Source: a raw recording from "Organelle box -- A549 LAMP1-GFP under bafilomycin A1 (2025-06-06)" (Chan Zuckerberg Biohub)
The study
Live A549 human lung adenocarcinoma cells, GFP-tagged at the endogenous LAMP1 (a marker for lysosomes), were given bafilomycin A1 (5 or 50 nM), which blocks lysosomal acidification, or the vehicle DMSO, and filmed from about 3 h or 20 h after treatment. Nine fields were filmed per condition; fields of one well may overlap and are not independent replicates.

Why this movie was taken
It is one field of the uninfected, DMSO (vehicle) 20 h condition, a control for the drug-treated wells. It was not chosen for what it shows and may be uneventful. Four panels of the same field: top left, LAMP1-GFP; top right, brightfield, one plane; bottom left, nuclear stain; bottom right, merge, GFP green and nuclei magenta. Spinning-disk confocal, 0.349 µm per pixel. There are only 4 frames, at 20, 21.65, 22.65 and 23.65 h after treatment, so cells can move, divide or detach unseen between them. GFP is a maximum projection that may not span the cells' whole depth. Fluorescence is shown reduced in size, with gamma 0.7 and fixed contrast; the brightest parts can saturate. No correction for bleaching, drift or focus was added.

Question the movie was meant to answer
In vehicle-treated cells, how do the LAMP1-GFP signal, the nuclei and the cells' shape look between 20 and 23.65 h after treatment, and does anything change?

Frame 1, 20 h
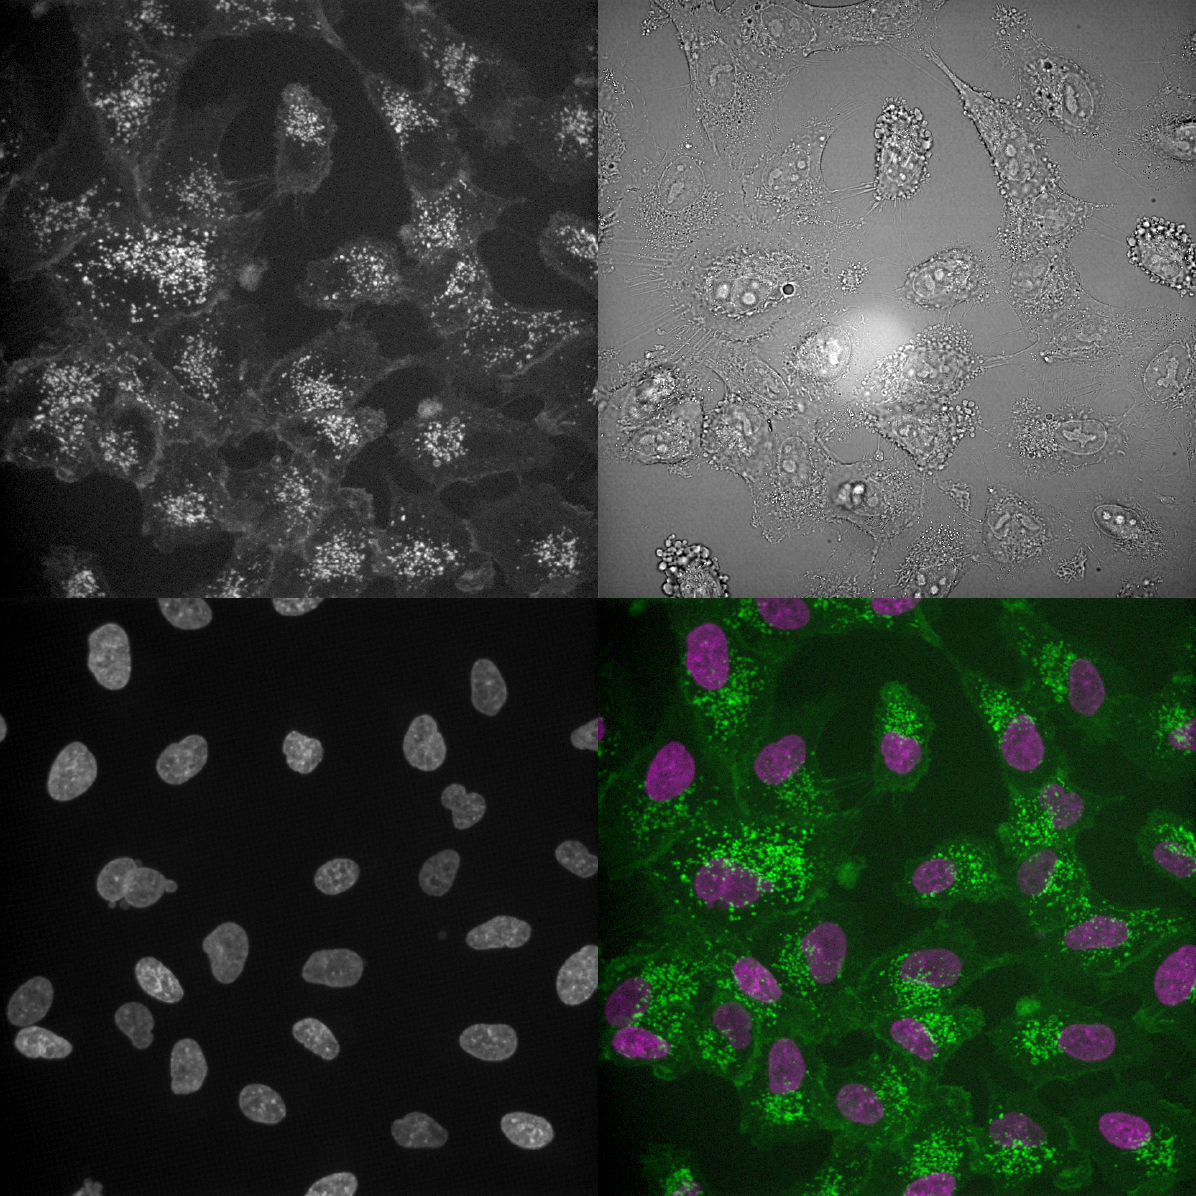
A549 cells, a lung adenocarcinoma line, maintain a population of lysosomes whose membranes are rich in LAMP1, a heavily glycosylated protein that shields the membrane from the enzymes inside. The V-ATPase pumps in protons to activate those hydrolases, while kinesin and dynein carry lysosomes outward or inward along microtubules. Bafilomycin blocks that pump; these cells received only DMSO, so they show how lysosomes and cells look without the block. LAMP1-GFP reports where the protein is and how much, not pH.

At 20 h most cells are spread and in interphase, mostly with smooth, oval nuclei and no mitotic figures. Each holds many separate LAMP1 puncta, mostly gathered on one side of the nucleus, probably around the microtubule-organising centre, with scattered ones further out. Faint LAMP1 at cell edges fits the small pool known to pass through the plasma membrane.

The culture is not uniform. One large cell has two overlapping nuclei or lobes with small buds, and an extensive lysosome field, suggesting an earlier failed division or missegregation; another nucleus is three-lobed. A few cells are compact and covered in blebs or vesicles, and several spread ones carry small blebs along their margins. One compact cell is tethered by thin fibres, probably left as it retracted; its nucleus is small but not fragmented, so stress or detachment is as plausible as early death. The blebbed cell at the lower edge has a knobbly cluster of nuclear lobes, either an old segregation error or fragmentation.

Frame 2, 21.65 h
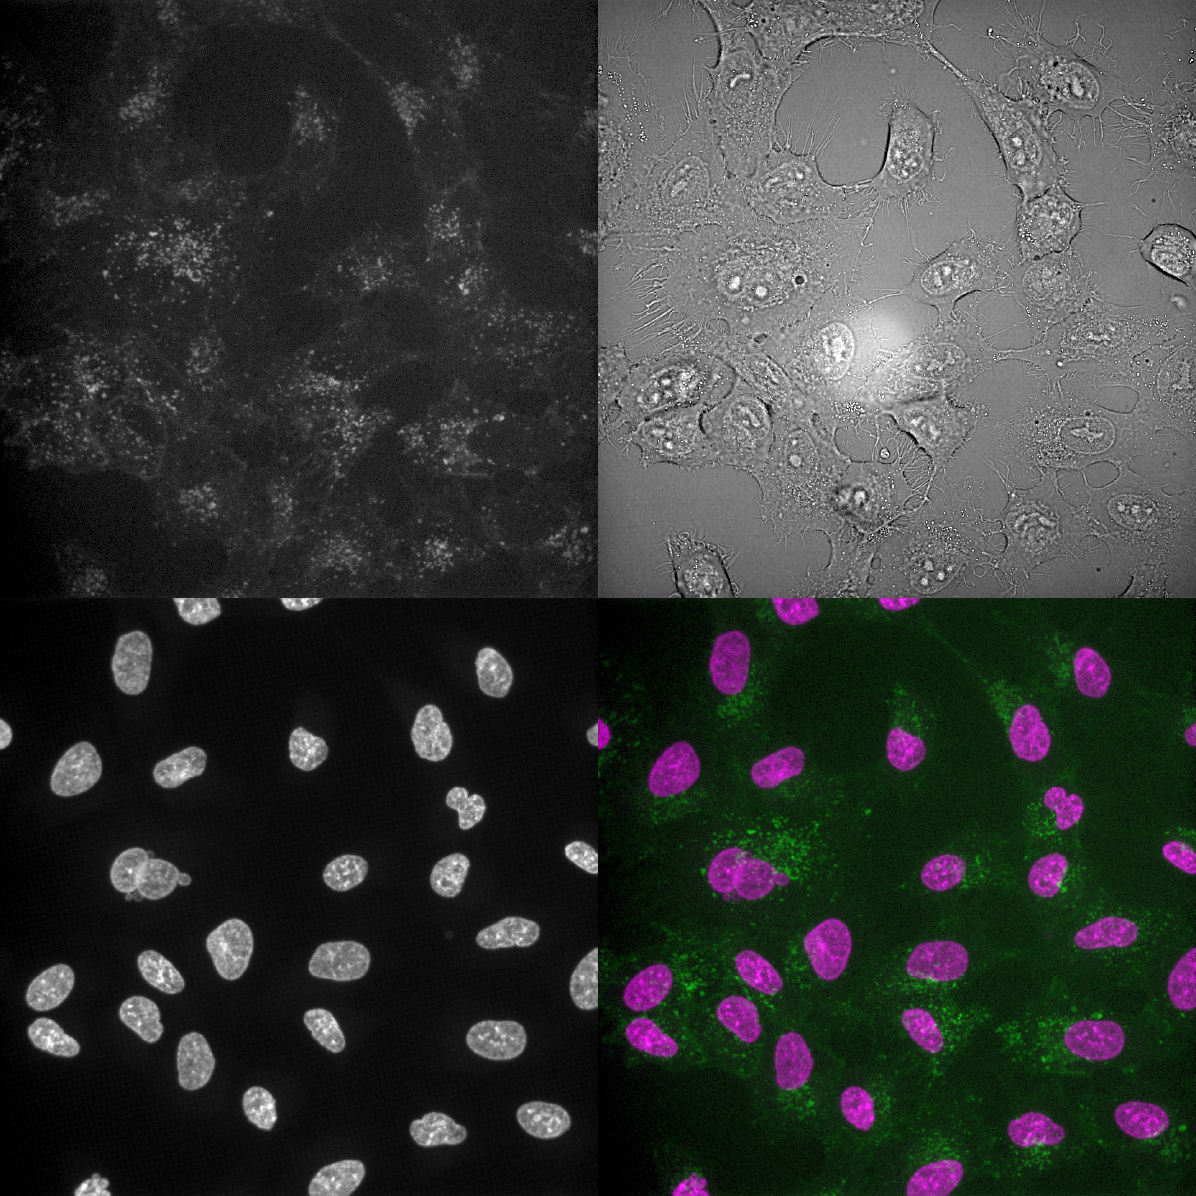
The blebbed cells have resorbed or lost their blebs, so that blebbing was reversible. The tethered cell and the one at the right edge now have mostly smooth outlines, and the one at the lower edge carries only fine spikes. No nucleus has newly broken up; the knobbly one at the lower edge was already so at 20 h. Early death is therefore not evident. Probably the actomyosin cortex reformed under the membrane and pulled the blebs back in, which takes 1-2 minutes in other cells (PMC4632591), though shedding is possible. Many cells now show crisp, concave margins with fine spikes, either filopodia or retraction fibres; a focus shift could sharpen them but hardly erase large blebs. Another field of this well also loses most of its blebs over this interval, which suggests a shared cause, perhaps recovery from handling.

LAMP1-GFP dims across the field, its puncta contrast falling to roughly 40% of the 20 h level, but the puncta stay beside the nucleus. LAMP1 normally lasts far longer than 1.65 h, so bleaching is likelier than lysosome loss. The same measure keeps about 80% elsewhere in this well and in a 3 h DMSO well, so these cells have probably received more light. Nuclear stain doubles while nuclear area falls only about 6%, so continued dye uptake is likelier than chromatin condensation; less loaded fields brighten later. No mitosis is visible, and the double-lobed nucleus keeps its buds.

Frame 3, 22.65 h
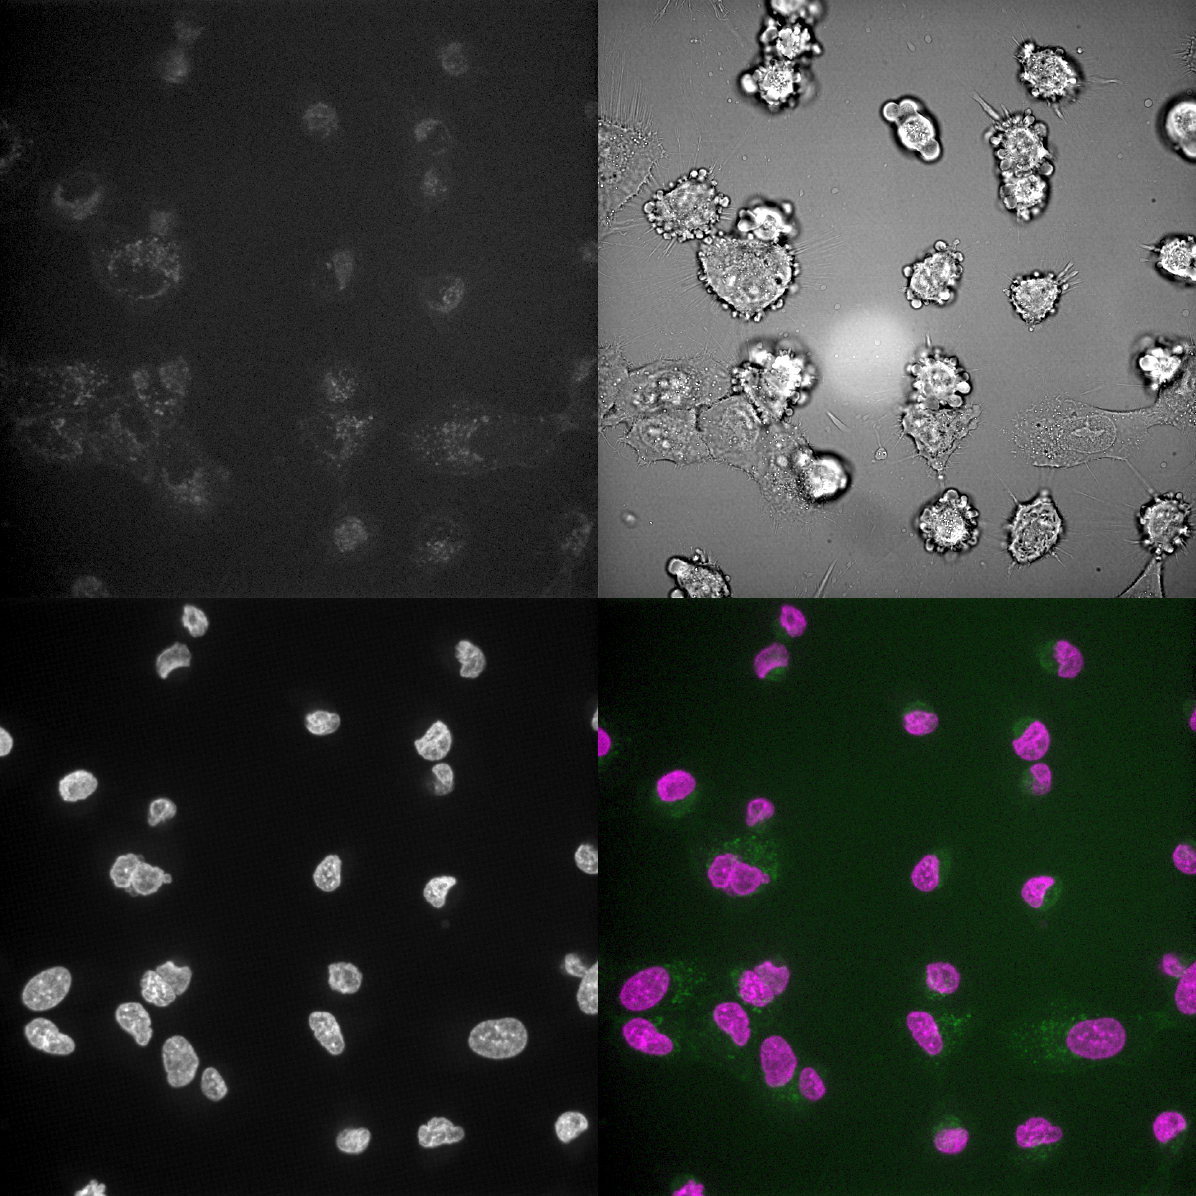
Most cells have pulled in and rounded up within an hour, probably because actomyosin contraction overcame their adhesions or the adhesions failed. Rounding leaves a cell with several times more surface than it needs, and in other cells this excess is stored as bleb-like protrusions (PMC4807848), which, with pressure pushing membrane off the cortex, would explain the crowded blebs. The tethered cell of 20 h already carries a few large, clear ones. The straight fibres are probably retraction fibres. The bleb-free state at 21.65 h did not last.

Median nuclear outline falls from about 180 to 110 µm², and nuclei in retracted cells are wrinkled or indented, while cells still flat, such as the lower-left group and the large cell at right, keep broad, smooth nuclei. In other cells the lamina folds when a cell is rounded and smooths only on full spreading (PMC10308086). None shows mitotic chromosomes or new fragmentation, so this is not division; early apoptosis remains possible. LAMP1 crowds beside the nucleus, often in its hollow, as the cytoplasm shrinks. The signal also dims in flat cells, supporting bleaching, though taller cells may partly leave the projection.

The collapse is local. In an overlapping field of this well, the cells that have rounded lie in or at the edge of the shared area, where LAMP1-GFP had already faded most, while cells beyond it are flat. A separate field of the same DMSO well is still mostly spread. This argues against DMSO or a well-wide lapse and makes light damage to dye-loaded cells, photographed repeatedly where fields overlap, the leading explanation, though the light dose is not recorded.

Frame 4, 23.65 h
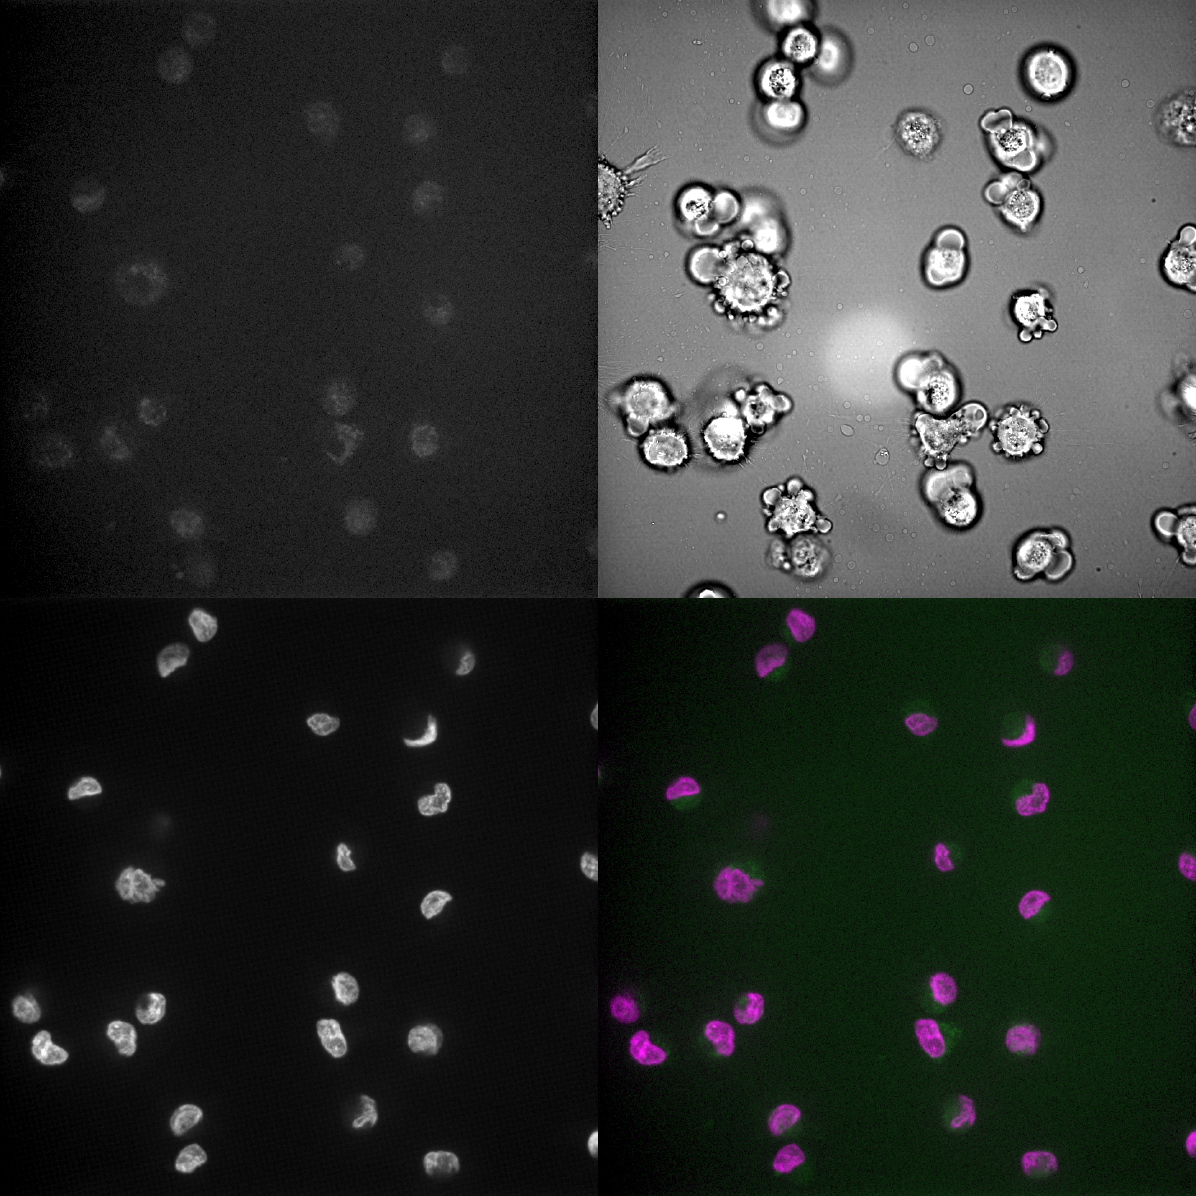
Contraction has now reached the cells that were still flat. The lower-left group and the large cell at right have rounded, and the latter's nucleus covers about two-fifths of its former area, as expected when spreading tension is lost. Most retraction fibres are gone, though a cell at the left edge still holds a bundle, and several cells lie out of focus, including the small neighbour of the double-lobed cell, whose nucleus is only a blur. These cells are probably lifting off the substrate.

Crowded small blebs have given way in many cells to a few large, clear ones, suggesting that membrane stays detached because cortex no longer reassembles beneath it. The once-tethered cell, which carried such blebs an hour ago, has gone further: it is now pale, grainy and bleb-free, and two other cells look alike. Lost optical contrast with the nucleus still present suggests a leaky membrane and diluted cytoplasm, as in necrosis, but no dye here reports permeability. One nucleus is a bright, thin crescent and others are patchy, so apoptosis or another lethal injury is plausible; still, no nucleus has clearly broken up anew, and compression could also make a crescent. Small vesicles lie around the cells, perhaps shed blebs.

LAMP1 is fainter and mostly a hazy perinuclear patch. Bleaching, crowding and defocus prevent reading this as lysosome rupture. Another field of the same DMSO well still has mostly flat cells with LAMP1 puncta, so this late field is not a healthy baseline for the condition.

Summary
A549 cells stay flat by balancing actomyosin contraction against adhesion. Their LAMP1-rich lysosomes, in other work carried along microtubules by dynein and kinesin, form a separate, largely juxtanuclear population. At 20 h most cells were spread, with mostly smooth interphase nuclei and discrete LAMP1 puncta, though a few were compact and blebbed. By 21.65 h those cells had lost their blebs, many margins were concave and spiked, LAMP1-GFP puncta contrast had fallen to roughly 40%, and nuclear stain had doubled. By 22.65 h most cells had retracted and blebbed, with smaller, indented nuclei; a few stayed flat. By 23.65 h the remaining flat cells had rounded, many cells carried large, clear blebs, and a few had turned pale and grainy as if their membranes leaked.

Contraction outrunning adhesion probably explains the retraction, and lost spreading tension the nuclear folding. Lethal injury is plausible, but no marker shows death and no nucleus has clearly fragmented anew. The collapse follows place rather than treatment: an overlapping field collapses first in the shared area, while a separate field of the same DMSO well stays mostly spread. Light damage, worsened by nuclear dye and repeated exposure where fields overlap, is therefore the leading explanation, not DMSO or a well-wide lapse. The light dose itself was not recorded.

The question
Yes, much changes. Cell shape is answered clearly: cells are mostly spread at 20 and 21.65 h, mostly rounded at 22.65 h and almost all rounded at 23.65 h. Nuclei brighten by 21.65 h while shrinking only slightly, then become folded and much smaller in outline (median about 200, 180, 110 and 80 µm² across the four frames), with no mitotic figure in any frame. LAMP1 is answered partly. Puncta dim sharply by 21.65 h, before most cells round, and by 23.65 h are mostly perinuclear haze. Bleaching probably dominates, with rounding and defocus added later, so lysosome number, LAMP1 amount and membrane integrity cannot be judged. Only 20 h, with reservations, serves as a baseline. The field does not represent the DMSO condition later on, because other cells in the same well stayed flat.

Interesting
1. Blebbing reversed before returning. Cells blebbed at 20 h were smooth or only spiked at 21.65 h and rounded with blebs by 22.65 h. A field of this well that largely stays flat also loses most of its early blebs, so the first blebbing is probably a survivable handling stress, separate from the later collapse. The reversal is clear, its cause a guess. Film more often in brightfield after handling, with a death marker.

2. Cells that lost more LAMP1-GFP tended to collapse. In the overlapping field, cells outside the shared area kept more GFP by 21.65 h and mostly rounded later or not at all. Excitation light would both bleach GFP and injure the cells; in other cells near-UV light is far more damaging than blue (PMC12738901). The pattern is clear, causation is not proved. Compare non-overlapping, dye-free and unilluminated fields, with the light dose recorded.

3. LAMP1 sat in nuclear hollows after retraction, and one nucleus became a crescent at 23.65 h. Crowded perinuclear organelles, or a vacuole, may indent a slackened nucleus; apoptotic chromatin margination is an alternative. My confidence is low to moderate. Image z-stacks with lamin, centrosome and caspase-3 reporters, plus a permeability dye for the pale cells.

